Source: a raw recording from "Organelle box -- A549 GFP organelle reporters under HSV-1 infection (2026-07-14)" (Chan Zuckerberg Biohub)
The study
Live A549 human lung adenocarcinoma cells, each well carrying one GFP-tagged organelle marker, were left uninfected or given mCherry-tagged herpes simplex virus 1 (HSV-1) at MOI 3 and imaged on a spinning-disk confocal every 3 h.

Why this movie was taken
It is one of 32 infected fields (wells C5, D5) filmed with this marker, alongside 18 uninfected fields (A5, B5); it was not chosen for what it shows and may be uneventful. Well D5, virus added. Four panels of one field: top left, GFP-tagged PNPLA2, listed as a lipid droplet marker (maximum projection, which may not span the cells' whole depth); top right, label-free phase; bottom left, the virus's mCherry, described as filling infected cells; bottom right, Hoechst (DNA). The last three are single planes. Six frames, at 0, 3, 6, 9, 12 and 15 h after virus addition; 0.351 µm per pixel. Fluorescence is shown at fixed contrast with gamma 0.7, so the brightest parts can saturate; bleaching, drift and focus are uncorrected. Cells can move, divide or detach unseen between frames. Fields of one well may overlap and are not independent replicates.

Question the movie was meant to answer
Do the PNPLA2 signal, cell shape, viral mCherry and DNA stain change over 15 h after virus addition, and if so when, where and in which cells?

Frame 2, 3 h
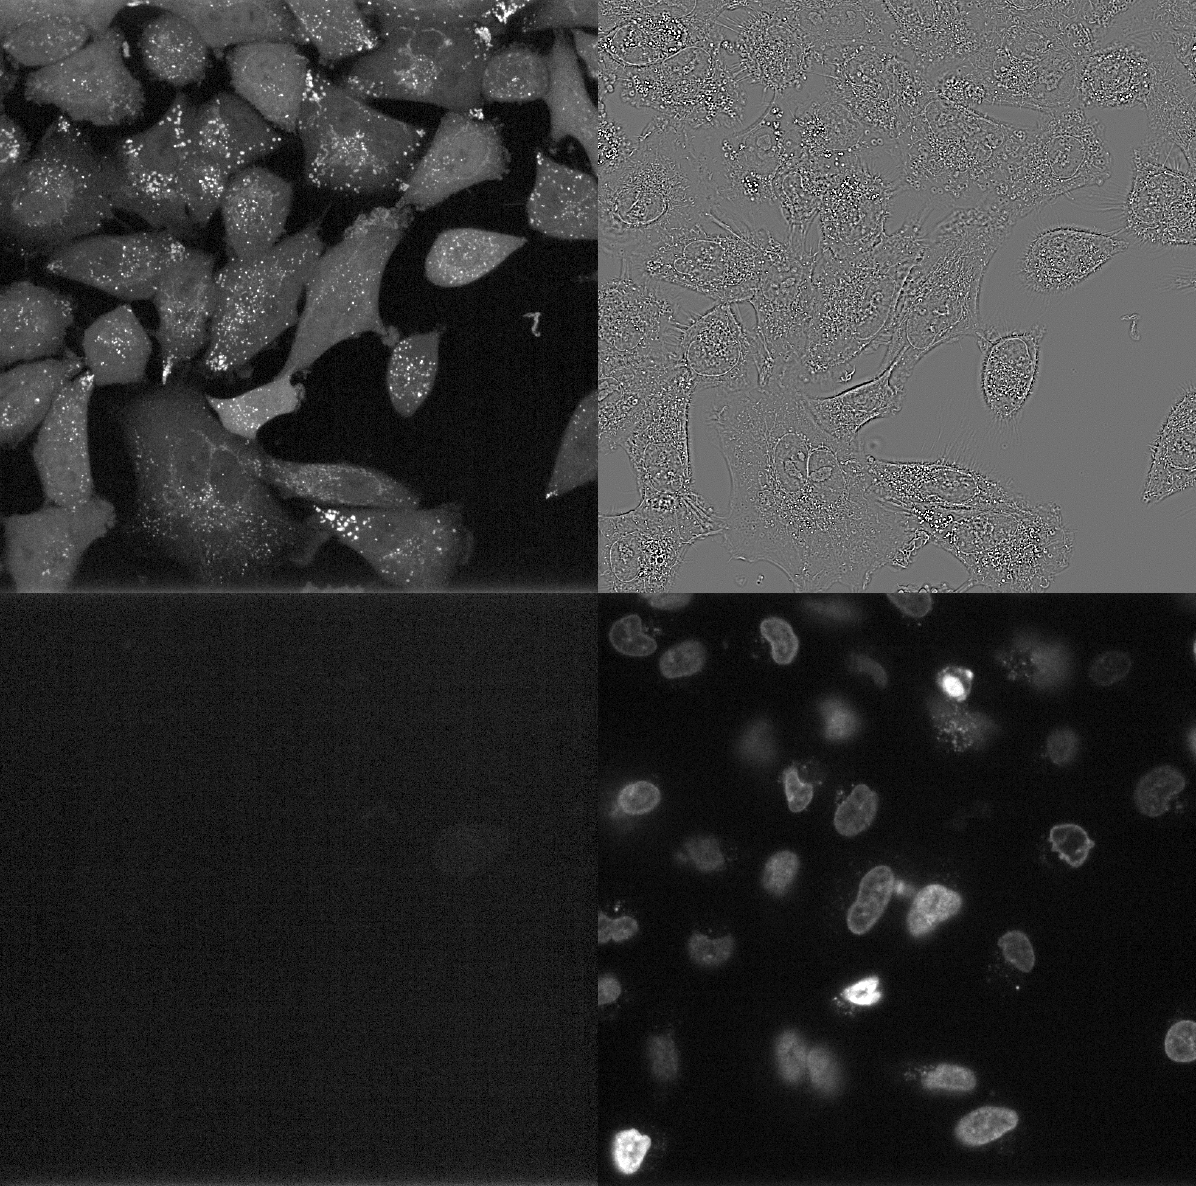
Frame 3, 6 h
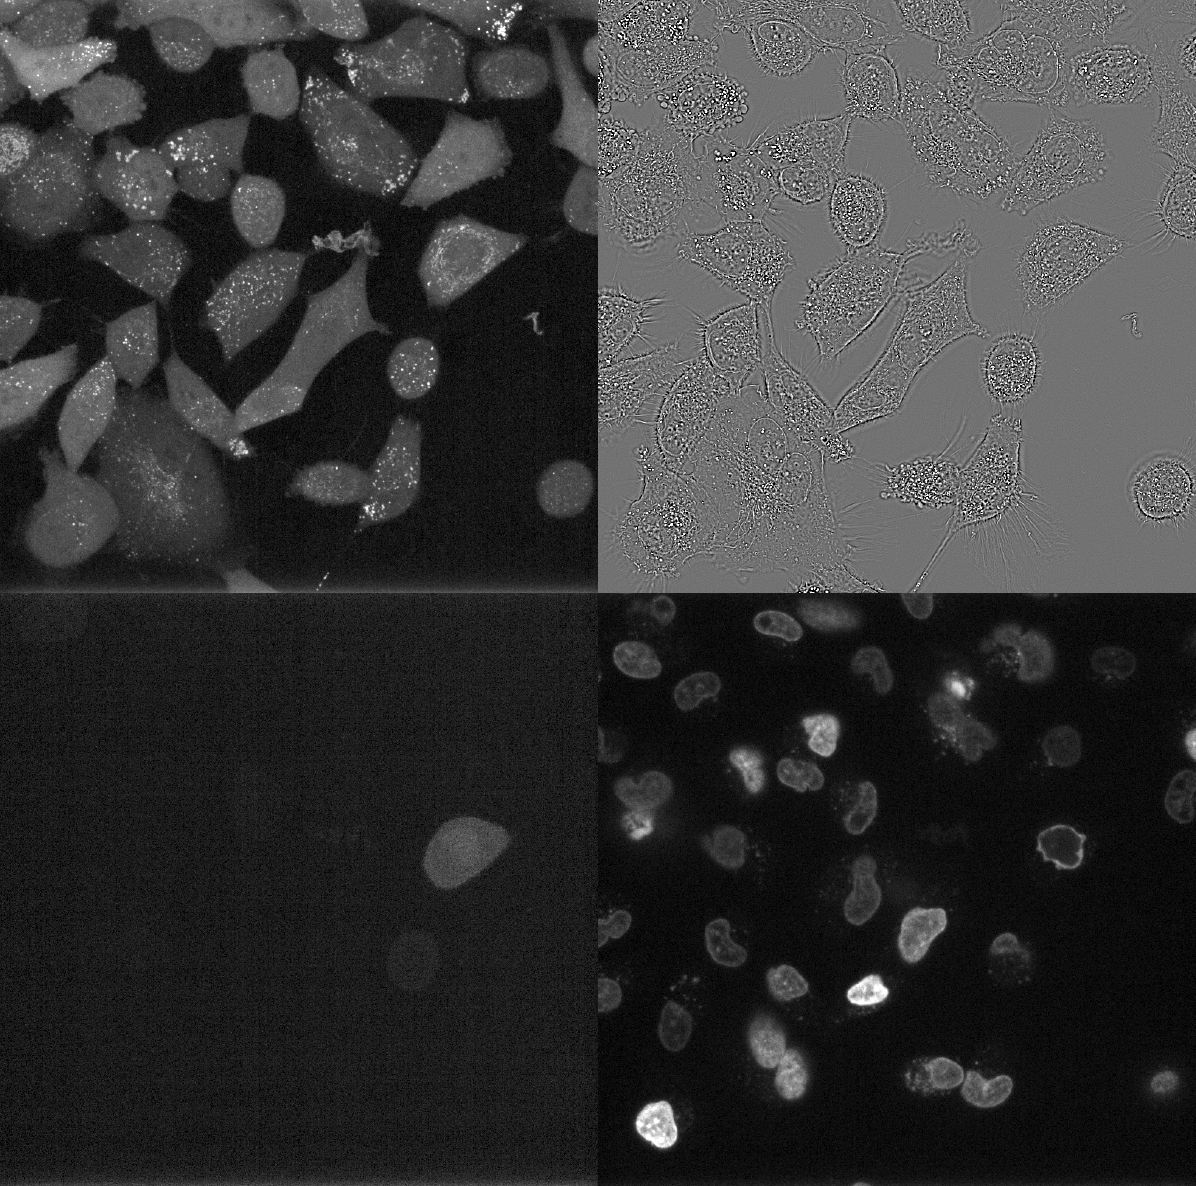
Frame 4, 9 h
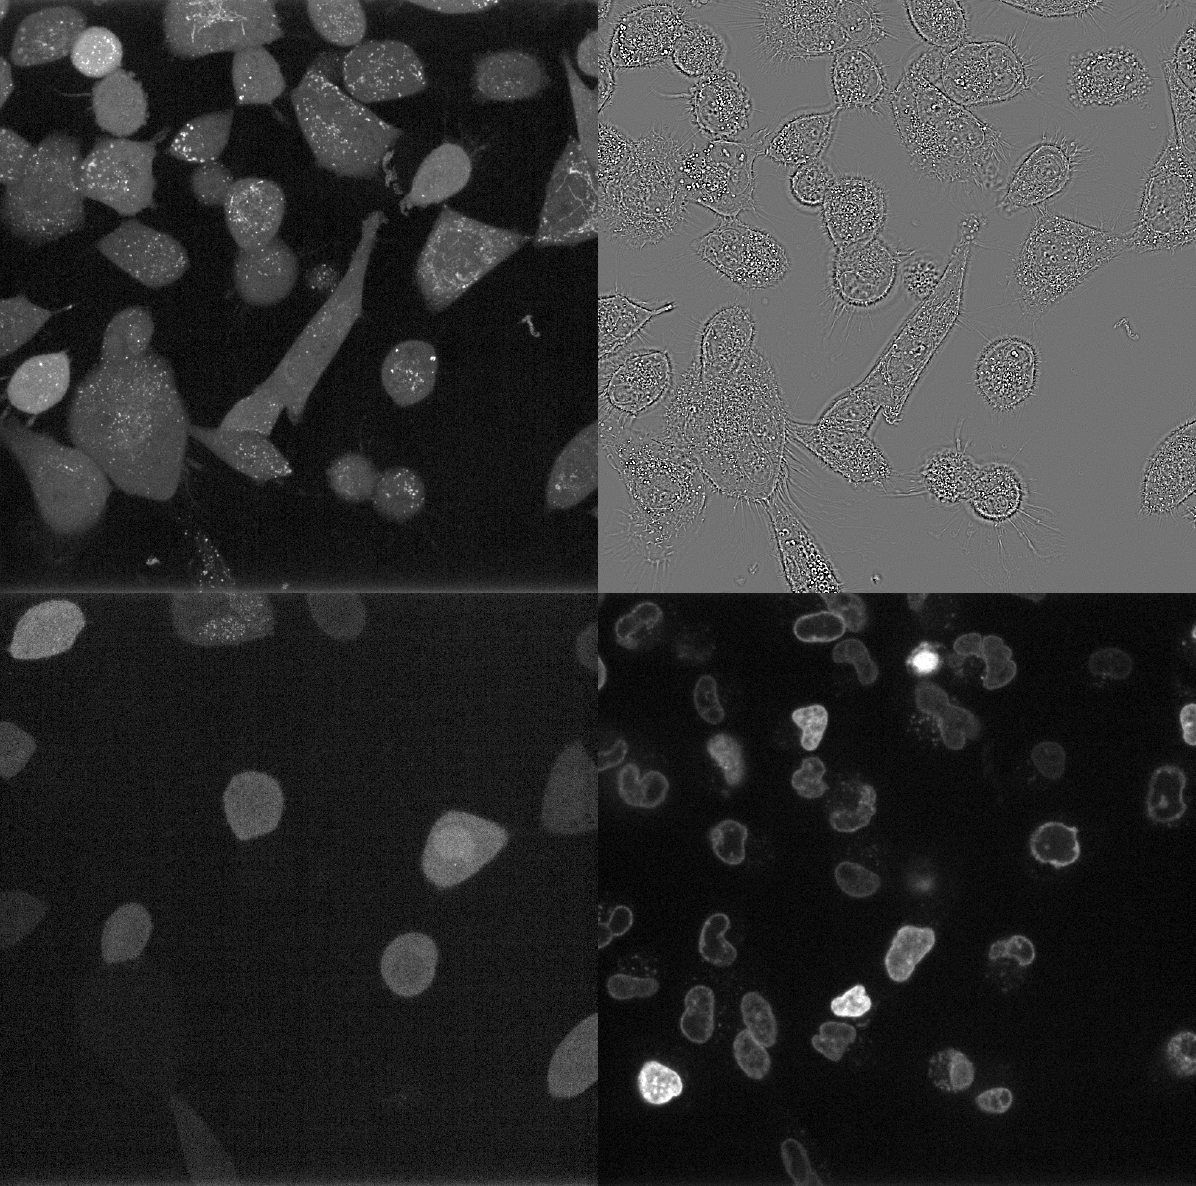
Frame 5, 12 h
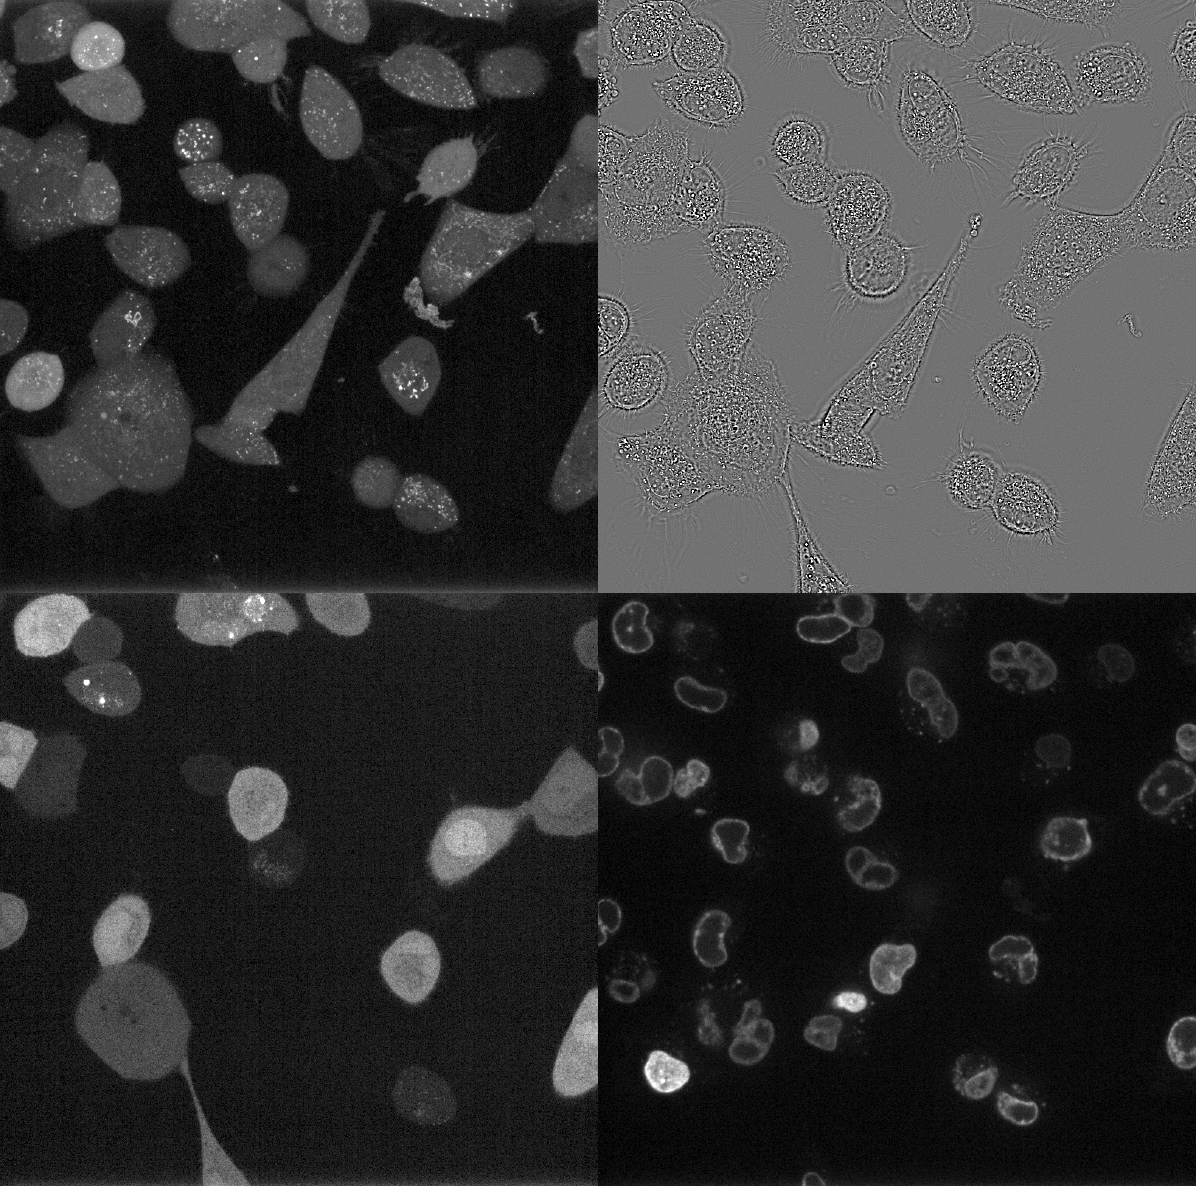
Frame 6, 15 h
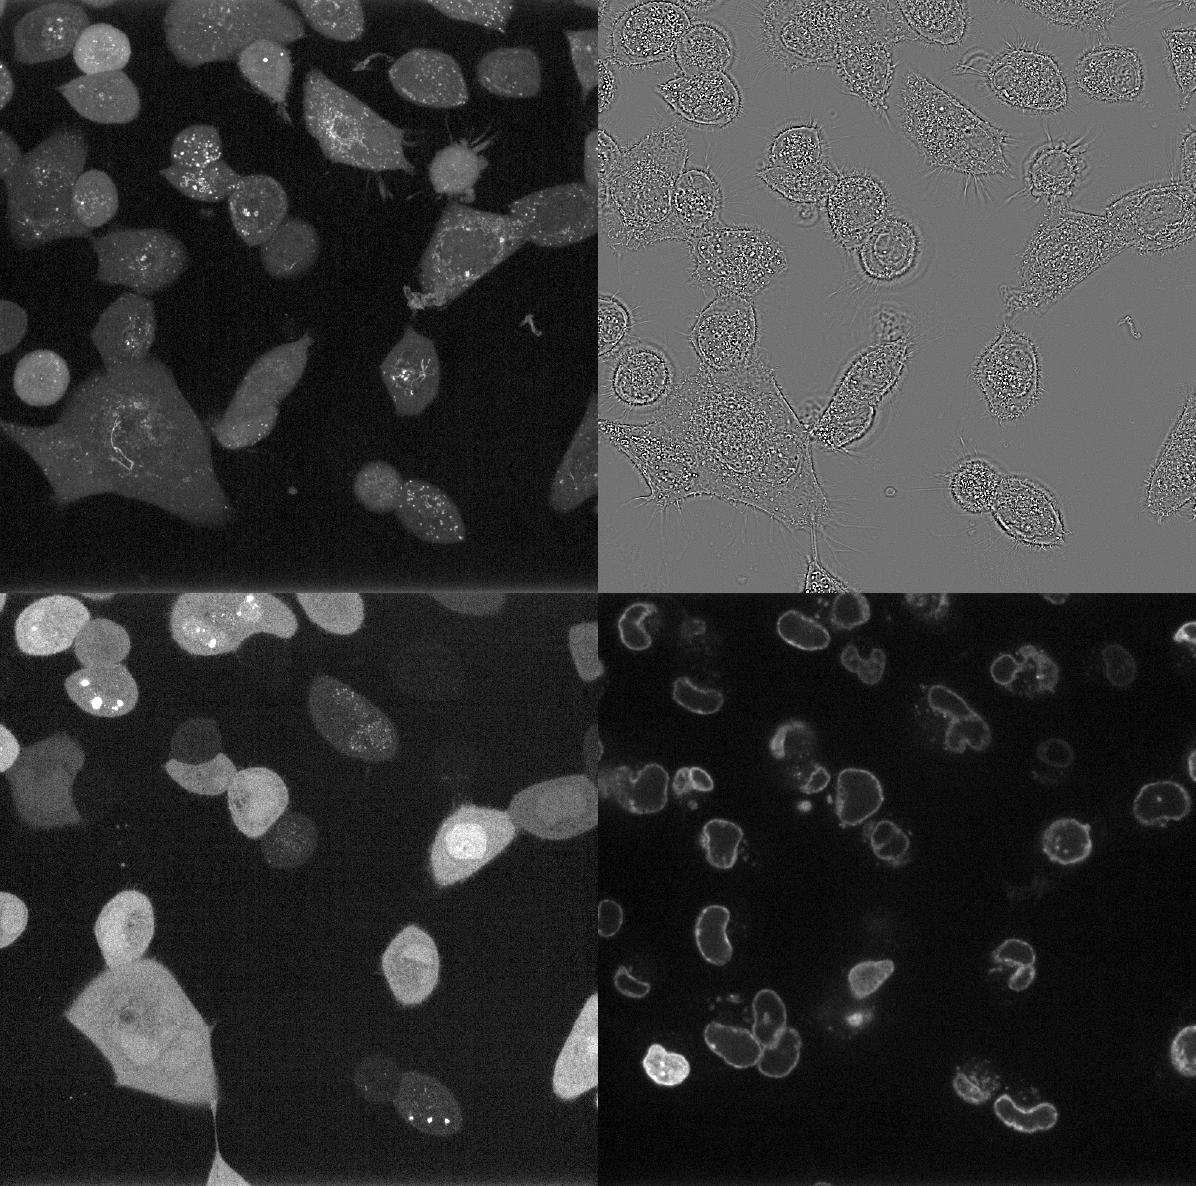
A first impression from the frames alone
PNPLA2 networks or threads appear in infected cells as they re-spread. Seen: the first cell broadens from a teardrop as its PNPLA2 becomes a perinuclear network at 6 h. The neighbour below goes from round to diamond-shaped while its PNPLA2 passes from puncta to short chains, coarse clusters and threads. The multinucleate cell and the newly positive upper-central cell both become angular between 12 and 15 h, when threads or a network appear in them. Known: HSV-1 remodels microtubules and mitochondria, and lipid droplets can move along microtubules. Inference: one cytoskeletal reorganisation may both re-extend the cell and align droplets or draw lipase onto elongated membranes. The neighbour's stepwise series fits reorganised droplets better than sudden recruitment to a new membrane. Flatter cells also show threads more clearly in a projection, and this is only four cells in one field.

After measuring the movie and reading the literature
Lipase threads do not follow cell re-spreading
In a few herpes-infected lung cells a fat-digesting enzyme forms threads or a net instead of dots, but this happened in cells that were shrinking or unchanged as well as in cells spreading out, so re-spreading does not explain it.

The proposed link between PNPLA2 threads and re-spreading did not survive testing. PNPLA2, a lipase, normally marks lipid droplets as dots. The first reader saw it form threads or networks in four infected cells as they spread out, and suggested one cytoskeletal cause.

The threads are seen in all four cells, but in two of them a fainter network was already visible before any mCherry: the multinucleate cell at 0-6 h and the upper-central cell at 3 h. Two edge cells also show networks at 9 h that are gone at 12 h.

Across two infected movies, area could be measured at thread onset in five cells. Two enlarged (x1.38, about x1.49), two barely changed (x1.05, x1.01) and one shrank to x0.67. Among isolated infected cells in all four infected movies, strong threads followed 2 of 9 enlarging and 1 of 5 shrinking intervals. Numbers are small, but they meet the reader's own condition for refutation.

Is infection responsible? In a first blinded round strong threads appeared in 5 of 48 infected, 0 of 36 uninfected and 1 of 24 early crops; the five came from four cells. In a second round they appeared in 8 of 84 mCherry-positive, 1 of 36 mCherry-negative crops from infected fields and 0 of 36 uninfected crops, differences that are not significant for strong threads (p=0.28 and 0.10). Adding moderate cases gives 17/84, 1/36 and 0/36, but many of these are coarse clumps, crops repeat cells, and the scorer had seen the movies. I also suspected that threads mark the first appearance of viral mCherry. That came out against: 3 of 39 low-mCherry and 5 of 45 higher-mCherry crops had strong threads.

Could processing produce it? A maximum projection can merge droplets at different depths into lines and show structures better in flat cells; this may explain chains, the neighbour's clusters and some of the multinucleate cell's changes. It is less likely for long smooth curves in compact cells, but the stacks were not available. Gamma and contrast affect visibility, not continuity. Three-hour sampling hides how threads form.

What remains is a descriptive finding: a minority of cells show PNPLA2 threads or networks. ER membranes, where ATGL accumulates when droplet delivery is blocked (PMC3138737), or mitochondria, which elongate and branch in HSV-1 infection (PMC9262197), are candidate locations. Neither organelle, cytoskeleton nor cause was tested here. The record says nothing on the point, and eight searches found no description of PNPLA2 threads in HSV-1 infection.

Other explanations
1. One cytoskeletal change re-spreads the cell and aligns droplets (reader's idea), about 0.1. For: 2 of 5 measured onsets enlarge. Against: 3 of 5 do not; 7 of 9 enlarging intervals lack strong threads (one of the 7, the neighbour, has chains and clusters).

2. Flatter cells show existing threads better in the maximum projection, about 0.2 for individual cells. For: multinucleate and upper-central cells had networks earlier while spread. Against as a general account: sharp networks in compact cells A, B and C. Stacks would be needed to exclude it.

3. Droplets clumping or queueing into chains, about 0.35. For: neighbour's stepwise series; most moderate-scored crops are coarse clumps. The projection can also join droplets at different depths into apparent lines. Against: long smooth curves in A, C and the right cell.

4. Ordinary PNPLA2 pattern, not caused by infection, about 0.3. For: multinucleate cell at 0-6 h; mCherry-negative cell E in field_C_5_6 at 15 h; rods in uninfected field_A_5_2; strong threads alone are not significantly commoner in mCherry-positive than control crops (8/84 v 0/36, p=0.10) or mCherry-negative crops from infected fields (8/84 v 1/36, p=0.28). Against: strong plus moderate 17/84 v 0/36 (p=0.003) and v 1/36 (p=0.012), but crops repeat cells, so these p values are too small.

5. Debris, saturation, splicing: unlikely; structures lie inside cells and change between frames.

Rivals overlap and can hold in different cells, so figures do not sum to one.

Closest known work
Nearest opened: PMC9262197 (passages read). Cryo soft X-ray tomography: HSV-1 makes mitochondria elongated and branched and transiently enlarges lipid droplets. Same: HSV-1, network-like organelle change. Differs: no PNPLA2, no live tracking, other cell types. Left as new: PNPLA2 itself seen as threads or a network in some HSV-1-infected A549 cells.

PMC7948757 (passages read): timestamp HSV-1 at MOI 3 in HFF; microtubule bundling and mitochondrial relocation round the juxtanuclear area; cells round up late. No lipase; no re-spreading in the passages read.

PMC3138737 (passages read): ATGL delivery to droplets needs GBF1/COPI; when blocked it accumulates on ER or ER exit sites. A known non-droplet location; no virus.

PMC2882321 (not opened): ICP0 dismantles microtubules. PMC7316345 (not opened): ATGL in hepatitis C assembly.

Eight searches found no report of PNPLA2 threads in HSV-1 infection; open-access titles and abstracts only.

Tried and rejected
MCherry-onset timing: in several hand-picked cells (C, A, D, upper-central, right, top) threads were first seen with first mCherry, but blinded crops show 3/39 at low and 5/45 at higher mCherry; with moderate cases 4/39 v 13/45 (p=0.055, in the opposite direction). Rejected as a claim.

Automatic thread detectors: counted dense puncta and missed obvious networks; not used as evidence. First watershed: wrong for multinucleate and upper-central cells; redone, where multinucleate and cell D at 12 h still failed and are unused. Fusion of the multinucleate cell with its lower-left neighbour: the neighbour stays mCherry-negative with its own bright nucleus at 15 h.

Limits of blinding: one scorer, who had already seen the movies and could recognise some cells; cells recur between frames and between the two rounds.

